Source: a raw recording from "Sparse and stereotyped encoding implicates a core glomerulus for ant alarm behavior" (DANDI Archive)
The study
The authors image odour-evoked calcium signals in the antennal lobe, the first smell centre of the brain, in living clonal raider ants (Ooceraea biroi), and ask how alarm pheromones are represented across its glomeruli and how alike this is between individuals.

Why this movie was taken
It is one of many recordings of different ants given alarm pheromones, general odorants or paraffin oil (negative control). Here a worker 98-104 days into adulthood received the alarm pheromone 6-methyl-5-hepten-2-one (12%) from 2.3 to 7.3 s. Olfactory sensory neurons express GCaMP6s (ObirOrco-QF2, 15xQUAS-GCaMP6s), brighter when calcium rises; their axons end in the glomeruli. Two-photon imaging of the right lobe; the archive gives up as lateral and right as anterior, but the picture may be rotated or mirrored. Left panel: fluorescence, dim planes brightened. Right panel: rise over the first two volumes, black 0% or less to white +244%; falls are not shown, and movement or depth drift can cause speckle, patches or bright edges. Both are maximum projections of 8 of 33 planes (35-140 µm deep, 15 µm apart), so depth is lost and structures between planes may be missed. Sideways movement was corrected; bleaching was not. 40 frames, about 1.2 s apart, 0-47.18 s; 0.385 µm per pixel, no scale bar.

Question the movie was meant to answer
Does the signal in the antennal lobe change around the odour, and if so where, when and for how long?

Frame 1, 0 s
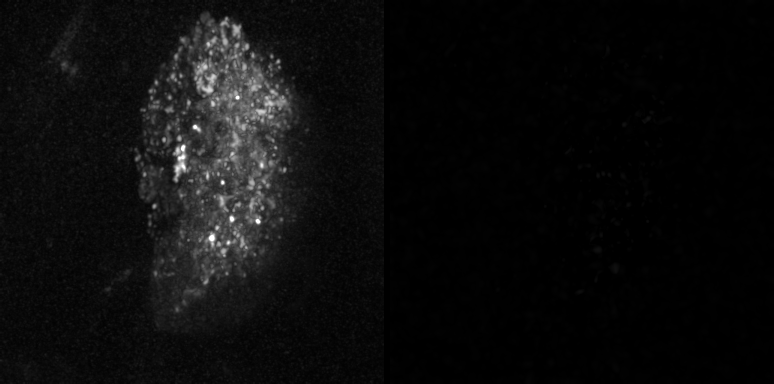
The antennal lobe is at rest, about two seconds before the alarm pheromone arrives. Olfactory sensory neurons in the antenna send axons into this lobe, and in insects generally those sharing a receptor converge on one glomerulus, where they synapse onto projection neurons and local interneurons. Ants have an expanded receptor family and, in this species, about 500 glomeruli. An odorant that opens Orco-containing receptor channels makes the neurons spike, and calcium enters their terminals through voltage-gated channels. GCaMP6s sits in these sensory axons, so it reports the lobe's input, not the projection neurons' output. The experiment asks whether 6-methyl-5-hepten-2-one recruits a few glomeruli or many.

Resting GCaMP fluorescence already outlines the lobe as a dense, granular neuropil. Its brightest spots are probably indicator-rich varicosities, axon bundles or indicator aggregates, and a ring-like patch near the presumed lateral end may be the rim of a glomerulus; brightness here mixes expression with calcium, so it does not by itself mark activity. The map of rises is almost empty, with only faint scattered specks and no glomerulus-sized patch. That is expected, because this volume helps define the baseline, so the emptiness cannot rule out steady spontaneous firing.

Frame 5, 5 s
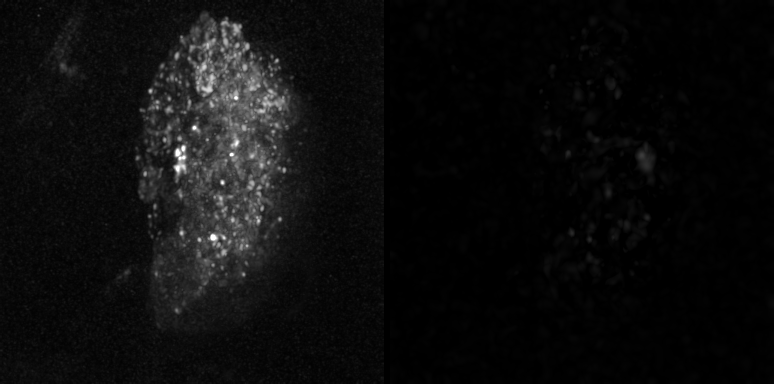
One compact region of sensory terminals near the presumed anterior margin, midway along the lobe, is probably taking up calcium as the alarm pheromone arrives. It is about the size of a single glomerulus. Its rise is clear by 4 s, within two seconds of odour onset, and persists at 5 s without obvious further growth, far below the top of the scale. Receptor-driven spiking opening presynaptic calcium channels would explain this, and a single patch would fit input from neurons sharing one receptor.

One caution is that a fainter patch sits there at 1 s, before the odour, so spontaneous activity or drift may contribute; the odour-linked part is the strengthening afterwards. The weaker specks elsewhere are less convincing: several bright resting puncta fade over the same seconds, suggesting tissue shifting in depth. Most of the lobe shows no coherent rise, so recruitment so far looks sparse, although glomeruli between the sampled planes could be missed.

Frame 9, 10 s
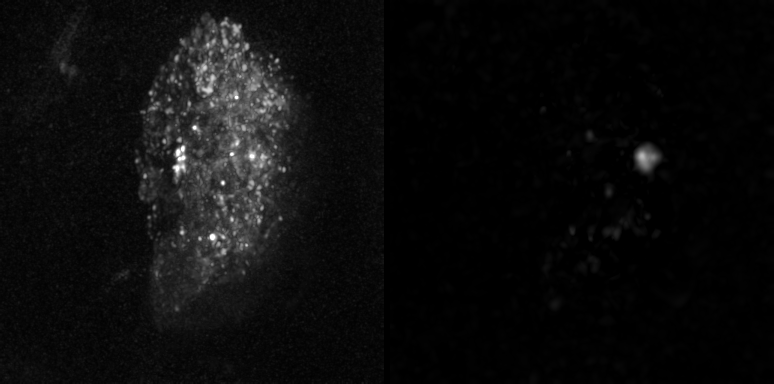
The sensory terminals in that one glomerulus-sized region are now much more strongly loaded with calcium, and most of the gain comes after the nominal end of the odour pulse. GCaMP6s signal there strengthens slightly by 7 s, does not climb at 8 s, then jumps by 10 s, when the same spot also stands out in the raw fluorescence. Its lobed, rounded shape suggests that many terminals within one glomerulus share the rise.

Continued receptor activation by lingering odour, with calcium building up faster than terminals clear it, could explain the late growth. An offset response is possible, while GCaMP6s's slow kinetics would prolong a signal more readily than cause a second jump. Depth movement may add to the step, since weaker spots elsewhere fade at 8 s and return at 10 s; I would not count those as recruited glomeruli. Drift alone fits poorly with so localized a gain, so input to the sampled lobe still looks sparse.

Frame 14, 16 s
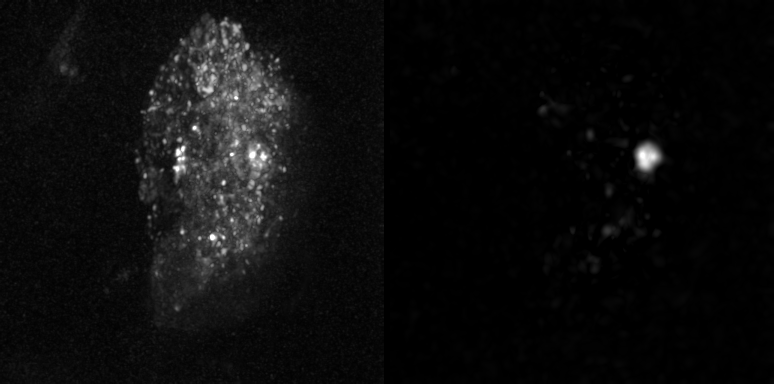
The sensory terminals in the single responding glomerulus-sized region are still gaining calcium almost nine seconds after the nominal end of the pulse, and faster than they did during it: the rise nearly doubles, from about +115% at 10 s to +210% at 16 s. GCaMP6s signal there climbs from 10 to 12 s, barely grows at 13 s, dips slightly at 15 s and is strongest at 16 s, when a cluster of puncta also brightens in the raw fluorescence. The dip coincides with fading of weak spots elsewhere, so it is probably depth movement rather than a pause in firing.

GCaMP6s decay would lower the signal by now, so calcium entry is probably continuing. Odour lingering around the antenna, or receptor neurons that keep firing after it leaves, could sustain it; a brief offset burst now looks less likely. No sensory adaptation strong enough to pull the signal down is evident.

The scattered weak patches strengthen together at 12 s and recede without steady growth, so they still do not qualify as recruited glomeruli. Sampled input remains sparse.

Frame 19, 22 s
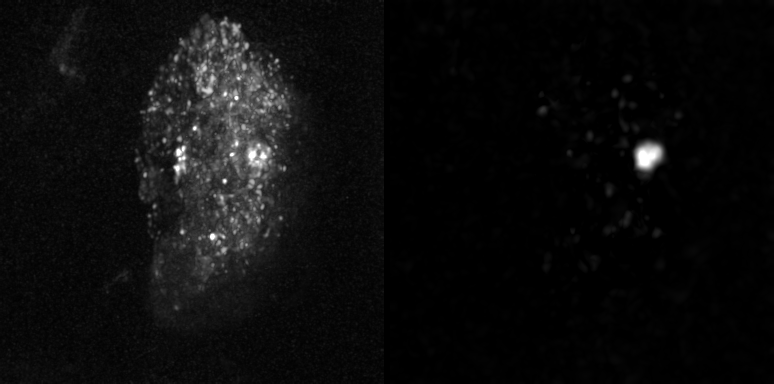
The sensory terminals in the responding region still hold high calcium some 15 s after the nominal end of the pulse, and they reach their strongest GCaMP6s signal so far at 22 s. The signal first sags at 17-18 s, then recovers from 19 s until much of its core is at the top of the scale (+244%), where further growth would no longer show. A faint bulge on the region's border is clearest during the sag, so the tissue probably shifted in depth; a brief drop in firing is also possible.

Indicator lag alone should not produce renewed growth this late. Lingering odour or prolonged receptor-neuron firing still fits best, although slow calcium clearance could help. The terminals could keep releasing transmitter, but projection-neuron output is unseen here.

Several weak puncta toward the lateral side persist from 17 or 19 s, while others fade. They are much smaller than the responding region and do not grow together, so I see no convincing second glomerulus.

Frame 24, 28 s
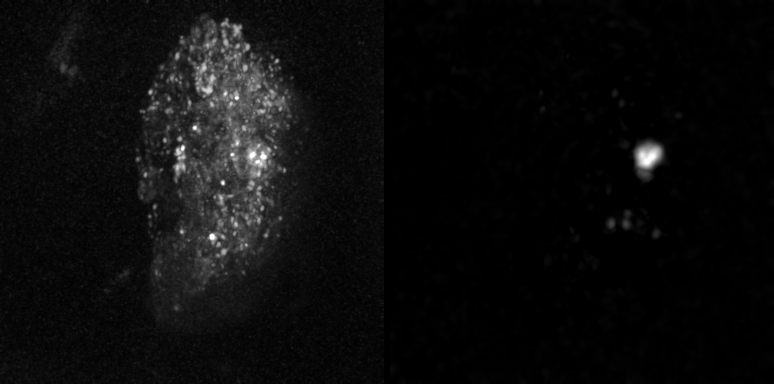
The sensory terminals in the responding region stop accumulating calcium at a measurable rate some 18 s after the nominal end of the pulse, then dip. GCaMP6s is strongest around 25 s, eases slightly at 27 s and is visibly lower at 28 s, though still far above baseline. The core is pinned at the top of the scale, which flattens the peak; the region's dimmer flank shows the dip better, losing about a quarter of its rise between 25 and 28 s. Calcium entry probably no longer outpaces clearance, as would happen if lingering odour thinned or the receptor neurons adapted.

One dip does not establish a decline: the border bulge again stands out as the core dims, as in the 17-18 s sag, which fits another depth shift. But the bulge also strengthens gradually from 23 s, and a thin dark gap now separates it from the core. It could be another lobe of this glomerulus or a weakly active neighbour.

A few puncta toward the presumed medial side strengthen at 24 s and persist, then change pattern at 28 s, while those toward the lateral side fade. Such opposite changes suggest tissue tilt or drift more than newly recruited glomeruli.

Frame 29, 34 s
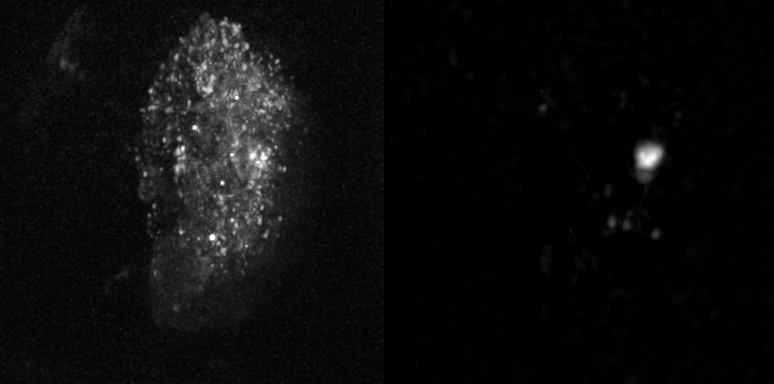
The sensory terminals in the responding region are still heavily loaded with calcium about 27 s after the nominal end of the pulse, now somewhat below their maximum. GCaMP6s signal there recovers from 29 s and at 30 s matches its 25 s peak, then eases by 34 s to about its 28 s level, with the region's unclipped flank roughly a quarter below its peaks. Calcium entry and clearance are probably near balance, kept there by lingering odour or continued receptor-neuron firing. Uncorrected bleaching would lower the signal, so it cannot explain the persistence.

The bulge stays visible even when the core is strongest, and looks broader as the core dims at 34 s. It is therefore more than a feature of the dips, but a depth shift could still produce that opposite change; whether it is a separate glomerulus remains open.

The puncta toward the presumed medial side persist without clear growth. One toward the lateral side, already present from about 11 s, had dimmed at 28 s and returns by 30 s. Small tissue displacements could explain both, so input still looks sparse.

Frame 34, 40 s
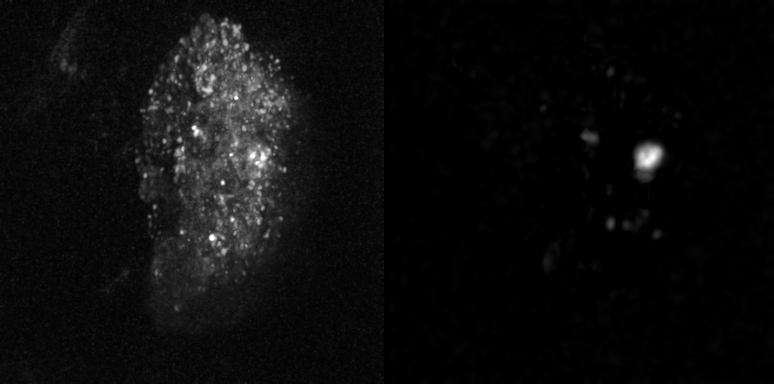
A second, smaller group of sensory terminals, on the posterior side of the responding glomerulus, may now be gaining calcium. A compact patch is absent at 36 s, appears at 38 s and strengthens through 40 s, while puncta at the matching place brighten in the raw fluorescence. Starting about 30 s after the nominal end of the pulse, it is poorly timed for a direct odour response, and a weaker patch already sat there around 10-16 s. A depth shift bringing bright puncta into a sampled plane is the better guess: about 10 µm away, a cluster of bright resting puncta has dimmed strongly since about 23 s without moving sideways, far more than bleaching would explain. Spontaneous firing remains possible, since the medial puncta stay nearly unchanged. I would not count it as a recruited glomerulus.

The terminals of the original region hold their level, only a few percent lower at 40 s than at 34 s. Calcium entry there probably still nearly matches clearance. The bulge persists behind its dark gap, without growth that would settle whether it is a separate glomerulus.

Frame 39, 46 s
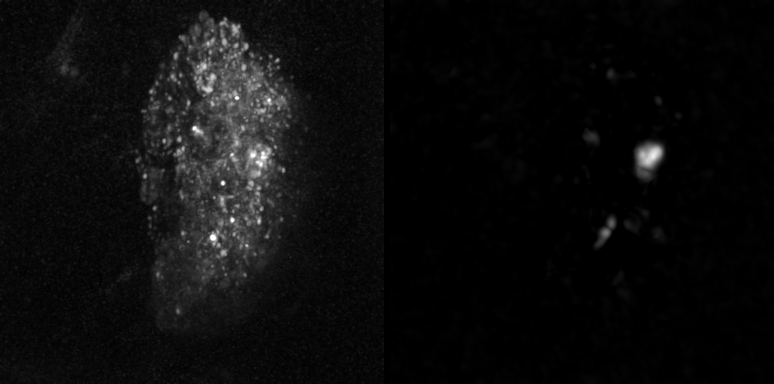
The sensory terminals of the original glomerulus-sized region still hold high calcium some 39 s after the nominal end of the pulse. Their GCaMP6s signal is slipping slowly, from about +215% in the core at 40 s to +190% at 46 s, so clearance may now slightly exceed entry, with lingering odour or continued firing still supplying most of the difference from rest. The bulge stays steady and its dark gap remains; a weakly active neighbour or a depth shift could explain it.

The posterior patch fades from about 42 s to roughly half its 41 s peak without growing to glomerulus size, which weakens the case for a recruited second glomerulus. Toward the presumed medial side, a punctum gains a neighbour at 44 s, and by 45-46 s they form a bright, narrow streak. This could be calcium in a short axon stretch with varicosities, but it lies at or beside one of the brightest resting puncta, where slight displacement could create a false rise, and a weaker spot showed there from 11 s to about 20 s. Sampled input therefore remains sparse: one convincing, long-lasting response, with no return to baseline seen.

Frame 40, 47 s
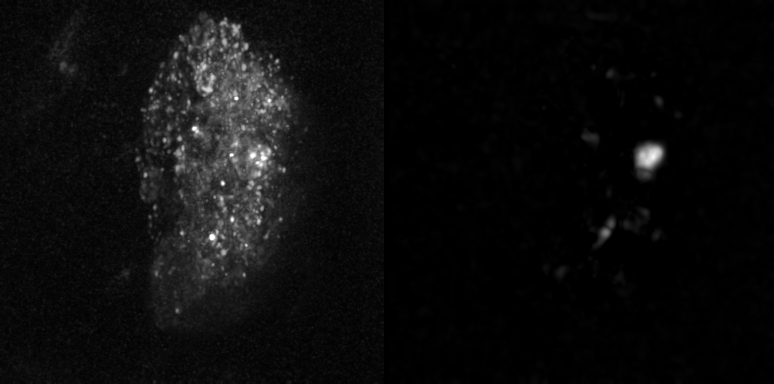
The sensory terminals of the original glomerulus-sized region end the recording still loaded with calcium, about 40 s after the nominal end of the pulse. The GCaMP6s signal in the core, near +200%, is slightly fuller than at 46 s but below its level at 40 s and well below the peaks at 25 and 30 s. Calcium has therefore fallen by only about a fifth to a quarter from its maximum, and clearance barely exceeds entry. Lingering odour cannot be separated from continued receptor-neuron firing.

The bulge dims slightly as the core fills out, as a small depth shift could produce, so its identity stays open. The medial streak keeps its peak brightness and loses only a little of its tail, while faint patches around it change. One further volume does not separate displaced bright puncta from calcium in a short stretch of axon.

Across the movie, the sampled input changes convincingly in one place, from about 4 s to the end. Its odour timing supports a pheromone response, but this trial alone, without a return to baseline, cannot exclude slow spontaneous activity or drift adding to it.

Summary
Olfactory sensory neurons carry odour information from the antenna to glomeruli. When they spike, calcium enters their terminals and GCaMP6s brightens, so this movie reports the lobe's input, not its output. At rest (0 s) the map of rises is almost empty. By 4 s, within two seconds of odour onset, terminals in one glomerulus-sized region near the presumed anterior margin gain calcium. Most of the gain comes after the nominal end of the pulse (7.3 s), with a jump by 10 s that depth movement may exaggerate. The signal climbs to peaks at 25 and 30 s, where the core exceeds the display scale (+244%), then settles about a fifth to a quarter lower and stays high to 47 s. Calcium entry probably nearly balances clearance, sustained by lingering odour or continued firing. A fainter bulge appears beside the core, and a small posterior patch strengthens at 38-41 s and then partly fades; neither is a convincing second glomerulus. Other weak spots come and go in ways that fit tissue displacement. Sampled input therefore looks sparse, as it does for other alarm pheromones in this species, which activate only a few of about 500 glomeruli (PMC11265976).

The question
Yes, the signal changes around the odour, convincingly in one glomerulus-sized region near the presumed anterior margin. It rises by 4 s, strengthens sharply by 10 s, peaks at 25-30 s and is still near +200% at 47 s, so it lasts at least 43 s and its end is not recorded. In a second recording of the same ant with the same odour, the matching region also rises, gains most of its signal after the pulse and stays high to the end; with 0.75% 4-methyl-3-hexanol, that place shows no rise distinct from the surrounding speckle. That repeat makes chance spontaneous activity or drift an unlikely main cause. The exact onset and size stay uncertain: the baseline is two volumes, a faint patch preceded the odour at 1 s, volumes are 1.2 s apart, the peak is clipped and depth movement was uncorrected. No paraffin-oil recording was compared, and unsampled glomeruli may also have responded.

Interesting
1. The terminals gain most of their calcium after the pulse and keep it, in both recordings of this ant. Lingering odour, prolonged receptor firing or slow clearance could explain this. In Drosophila, some odorants keep a receptor neuron firing for minutes after a half-second pulse (PMC4735300), so prolonged firing is plausible. I am confident of the persistence, not its cause. Measuring odour at the antenna with a photoionization detector, alongside sensillum recordings and longer imaging, would separate them.

2. A weaker bulge borders the core, with a dark gap at 28, 40 and 47 s. It could be a neighbouring glomerulus receiving weak input, or a lobe of the same one. I am unsure, because it is clearest during some core dips and almost absent in the second recording, although that one may sample different depths. Finer depth sampling, glomerular boundary labelling and a concentration series would help.

3. The posterior patch at 40 s matches a weaker spot present at 10-16 s, near bright resting puncta that dim strongly from about 23 s. Recurrence could mean intermittent spontaneous firing, but displaced puncta seem likelier. Odour-free recordings with a calcium-insensitive red reference in the same axons would distinguish them.

